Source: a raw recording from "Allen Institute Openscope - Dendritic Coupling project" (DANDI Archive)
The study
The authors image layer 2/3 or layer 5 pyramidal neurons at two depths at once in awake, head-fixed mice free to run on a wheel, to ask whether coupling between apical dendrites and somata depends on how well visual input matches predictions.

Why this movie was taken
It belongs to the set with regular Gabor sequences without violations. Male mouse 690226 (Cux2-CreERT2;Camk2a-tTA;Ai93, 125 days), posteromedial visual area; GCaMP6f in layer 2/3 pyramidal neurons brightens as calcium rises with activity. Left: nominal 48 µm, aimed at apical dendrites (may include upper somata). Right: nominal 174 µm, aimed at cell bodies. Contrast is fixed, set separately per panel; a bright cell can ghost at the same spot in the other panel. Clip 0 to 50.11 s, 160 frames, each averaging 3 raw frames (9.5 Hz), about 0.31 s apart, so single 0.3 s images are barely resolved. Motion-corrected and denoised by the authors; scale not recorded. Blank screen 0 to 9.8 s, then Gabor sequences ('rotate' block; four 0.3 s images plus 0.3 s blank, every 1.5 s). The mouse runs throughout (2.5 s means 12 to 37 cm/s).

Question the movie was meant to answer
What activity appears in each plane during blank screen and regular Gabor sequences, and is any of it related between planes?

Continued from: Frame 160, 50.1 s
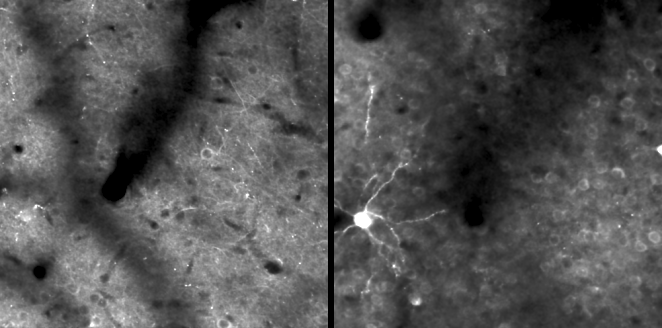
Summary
Layer 2/3 pyramidal neurons gather input on apical dendrites near the surface and fire from somata below. GCaMP6f reports calcium entering through spikes, including those travelling back into dendrites, and through dendritic events. While the mouse ran before a blank screen, sparse cells were already active. A deep neuron just outside the field lit its whole arbor at 1.9 and 5.0 s, and again at 24.0 and 43.2 s. One broad set of shallow dendrites flared at 2.2, 14.5, 18.9 and 47.3 s in the same pattern. The filled soma flared repeatedly, most extensively at 50.1 s. During the sequences large events were no more common, but the diffuse signal of fine processes began to rise and fall with each sequence in both planes. Visible dendrites usually dimmed before their soma, as expected if thin branches clear calcium faster.

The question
Both planes were active in the blank, so much activity needs no visual pattern. Yet sequence timing is present. The diffuse signal cycled at 1.5 s, by about 2% either side of its mean in the deep plane and 1% in the shallow one, cresting about 0.6 to 1.2 s into each sequence. In mouse primary visual cortex, neuropil likewise responds more reliably than neighbouring somata (PMC5519560). One deep soma, silent in the blank, fired six times (11.3, 12.9, 14.5, 21.7, 35.3 and 46.0 s), each rise starting as a sequence ended, though it skipped most sequences. Some shallow branches also kept time, each at its own stage.

Two links between planes recur. A blurred deep soma with its dendrites rose with the same shallow branches at 4.7, 7.2, 9.5 and 28.0 s, and the soma beside the central vessel rose with two shallow segments at 2.2, 5.7 and 42.2 s. One neuron with its tuft is the simplest reading of each, but no trunk is visible, and 0.3 s sampling hides order. Other events lack partners: the broad shallow set has no clear deep soma, and the filled soma's 31.5 s flare has no clear shallow match.

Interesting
First, the broad shallow set repeated four times, once in the blank. It could be one tuft or a group sharing feedback input. I am sure of the repetition, unsure of the cause. Tracing the branches through a volume stack and correlating them over the full session would tell.

Second, the thick branched dendrite fired in closely spaced events (15.4 and 17.0 s, then 23.3, 25.8 and 27.4 s), and its candidate somata joined only some. Partial coupling or a wrong parent would both explain this; fast voltage imaging along a traced cell could separate them.

Third, the edge neuron's proximal wedge brightened at 12.6 and 13.9 s while its branches stayed dark. Modest firing that fails to light the dendrites is possible, so is another cell; recording with its soma in view would decide. The filled nucleus may also mark high indicator expression altering excitability, a guess testable with a nuclear marker and targeted electrical recording.

